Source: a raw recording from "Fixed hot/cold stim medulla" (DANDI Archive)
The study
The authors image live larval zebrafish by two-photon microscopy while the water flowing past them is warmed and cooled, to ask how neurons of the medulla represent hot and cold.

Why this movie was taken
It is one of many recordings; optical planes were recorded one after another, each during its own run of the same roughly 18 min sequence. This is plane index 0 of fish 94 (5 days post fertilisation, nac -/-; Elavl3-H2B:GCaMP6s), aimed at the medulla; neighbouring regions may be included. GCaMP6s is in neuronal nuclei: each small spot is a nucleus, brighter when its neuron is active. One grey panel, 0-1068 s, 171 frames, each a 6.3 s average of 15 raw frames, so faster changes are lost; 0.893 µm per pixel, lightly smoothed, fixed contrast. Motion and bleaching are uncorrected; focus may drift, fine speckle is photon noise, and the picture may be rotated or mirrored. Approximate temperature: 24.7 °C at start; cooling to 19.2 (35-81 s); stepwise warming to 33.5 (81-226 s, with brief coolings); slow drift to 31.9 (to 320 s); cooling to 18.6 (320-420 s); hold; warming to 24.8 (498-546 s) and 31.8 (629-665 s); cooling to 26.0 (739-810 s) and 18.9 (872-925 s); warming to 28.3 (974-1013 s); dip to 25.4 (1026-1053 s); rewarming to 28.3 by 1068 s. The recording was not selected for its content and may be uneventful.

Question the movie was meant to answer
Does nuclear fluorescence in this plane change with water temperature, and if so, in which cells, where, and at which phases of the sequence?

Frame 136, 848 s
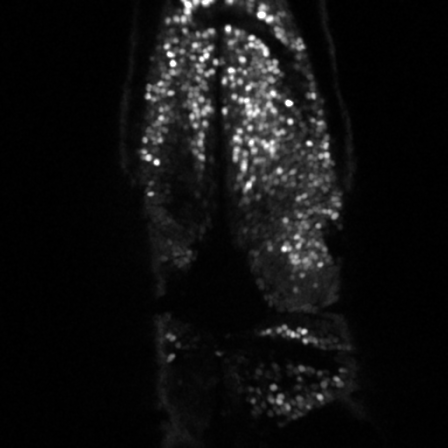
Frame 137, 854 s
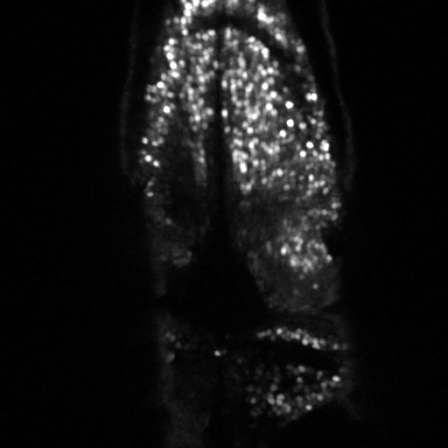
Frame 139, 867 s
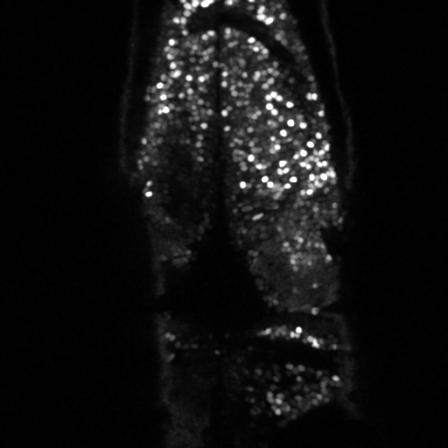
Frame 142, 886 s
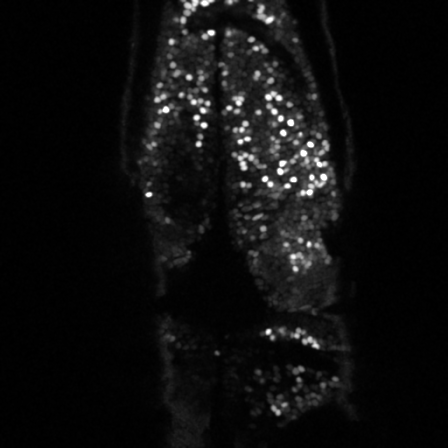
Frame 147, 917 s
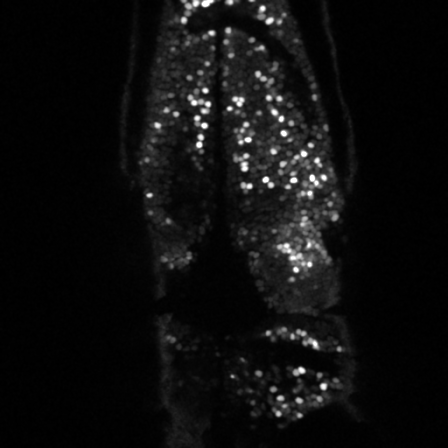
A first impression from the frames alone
A brain-wide burst leaves a separate, sparse set of neurons firing for about two minutes. Seen: well-separated mid-lobe neurons, mostly dim at 823 s, switch on at 854-867 s as the medial burst fades. Many stay bright through cooling and the cold hold to 974-986 s. The contact sheets show no comparable residue after the 126 s burst, and the notes report that most of the 810 s burst had faded by 823 s. Known: nuclear GCaMP6s decays over seconds, so it cannot hold a signal this long without continued spiking or raised calcium. In other larval zebrafish work, struggling or failed swimming can trigger brain states lasting tens of seconds. Inference: the third burst may have crossed a threshold into a latched post-struggle or arousal state that temperature does not drive.

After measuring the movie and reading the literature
Hindbrain neurons stay bright after one burst
After one sudden, widespread burst of activity in one young zebrafish's hindbrain, 32 of 102 nerve cells that are not cold-responsive were still bright about 40-100 seconds later while the typical other cell had faded; whether the burst alone or the cooling that followed kept them bright could not be tested.

What cannot be said comes first. This is one event in one plane of one fish, without tail recording, without a repeat at constant temperature, and with a display that clips most of the cells concerned. Cause and mechanism are untested.

What is seen is solid. At about 842-867 s, near 24.5 °C, 143 of 178 nuclei in the medulla brightened. After removing cells also bright in the earlier cold hold, 102 burst cells remain: 32 were still raised at 905-970 s, 67 were not. Their residues form two groups with a gap between. 27 of the 32 lie in the right mid-lateral lobe. They turn on with the burst and before the listed cooling, not as it fades.

The transient cells decay with a time constant near 22 s. In the 21 persistent cells with an unclipped tail the median is 65 s; the distributions overlap, and 11 persistent cells stay clipped too long to fit. The same cells had no tail after the 126 s burst. Surrounding dim nuclei keep their texture, so focus is not the reason. Averaging over 6.3 s cannot create a minute-long signal, but clipping can flatten a decay into an apparent plateau.

Continued firing is the preferred reading. In well-registered frames 12 of 32 persistent cells re-rise against 7 of 67 transient ones (10 against 1 at a stricter threshold). Passive clearance would need a peak about ten times the display maximum. Cells stop at different times and 14 of 32 are raised at the end, which argues against one latched state.

Cooling is the main rival. It followed this burst at once, and the mean falls faster on rewarming. In unburst planes of the same fish only 0, 4 and 4 cells span both windows, against 36 here; yet late activity in non-cold-hold cells does occur without a burst, up to 44 of 313 in plane 7. A joint effect is therefore open.

No clear repeat was found in 5 movies. Fish 92 had the one comparable burst, with median residue 0.05 and a fluctuating minority of 16-20 of 82 cells. Fish 90 is not testable.

The record does not mention this and no source paper was found. The nearest paper opened, PMC12265949, shows persistent lateral medulla activity after futile struggles, quantified over 60 s. What is left as new is the tail after one burst only and its persistence through a temperature change. I hold it as a probable new case of a known kind.

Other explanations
1. Burst followed by cooling. For: the only large burst followed at once by cooling; P falls faster on rewarming (0.017 per s against 0.010); late activity in non-cold-hold cells occurs in unburst planes, 44 of 313 in plane 7. Against: onset before cooling; only 0-4 cells per unburst plane span both windows; 20 of 32 remain raised at 1000-1020 s after cold cells have dropped (0.044 per s). About 0.3 as main cause; not excluded as contributor.
2. Slow clearance of a large calcium load, magnified by clipping. For: 72% of P cells clipped at frame 139; bright N tau reaches 92 s at the 90th percentile; P tails start as low as 28 s. Against: median N tau 23 s; a 22 s tail needs about ten times the display maximum to give 0.41 at 937 s; re-rises. About 0.15 as main cause.
3. Focus or motion: texture test passed; below 0.03 for the overall effect. Re-rises after 980 s are less safe because frames 159-163 register poorly.
4. Seizure-like discharge or photodamage: 14 of 32 never return to baseline in the movie. Against: the same cells fired at 126 and 546 s; plane 1, presumably recorded later, looks ordinary. About 0.1. This overlaps with sustained spiking.

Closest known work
Nearest, opened by passages: PMC12265949. In larval zebrafish, futile struggle-like swims are followed by persistent activity of swim-suppressing lateral medulla neurons (L-MO), through noradrenaline, astroglia and adenosine; passivity lasts tens of seconds and activity is quantified over 0-60 s. Same: hindbrain, excitatory event, then persistent lateral cells. Differs: no behaviour here, cells spread through mid and lateral lobe, some brighter for longer than 60 s, no anatomical registration. Left as new: a tail after one burst but not after a smaller earlier burst in the same cells, and its persistence through a temperature change.
PMC12889612 (opened by passages): futility-induced passive state of several tens of seconds with brain-wide changes; not a residue after a burst at a temperature phase.
PMC7729299 (not opened, opening only): sensitisation for at least 30 min after an aversive chemical; loosely related.
PMC4584246 (not opened, opening only): bistable Purkinje neurons in larvae; latched firing in other cells.

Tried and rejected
Registration script failed once, replaced. Focus tested and rejected. 61 cold-hold cells set aside, so any burst-persistent cells among the 26 shared ones are not counted. Re-rise count of 21 of 32 included poorly registered frames and had no control; replaced by the windowed count with controls, where cold cells also re-rise (26 of 61 at 0.15). Pairwise correlation of 0.07 had no null and is not used. Halo-area check is contaminated by neighbours and not used; in it the bright area shrinks steadily, which suggests clipped peaks decay under the plateau. Leak from cold neighbours: 0 of 32 P cells have one within 6 px. The mean P tau of 174 s is inflated by clipping and replaced by single-cell tails. Left-right difference (4 of 38 against 28 of 105) not interpreted because the plane is tilted.

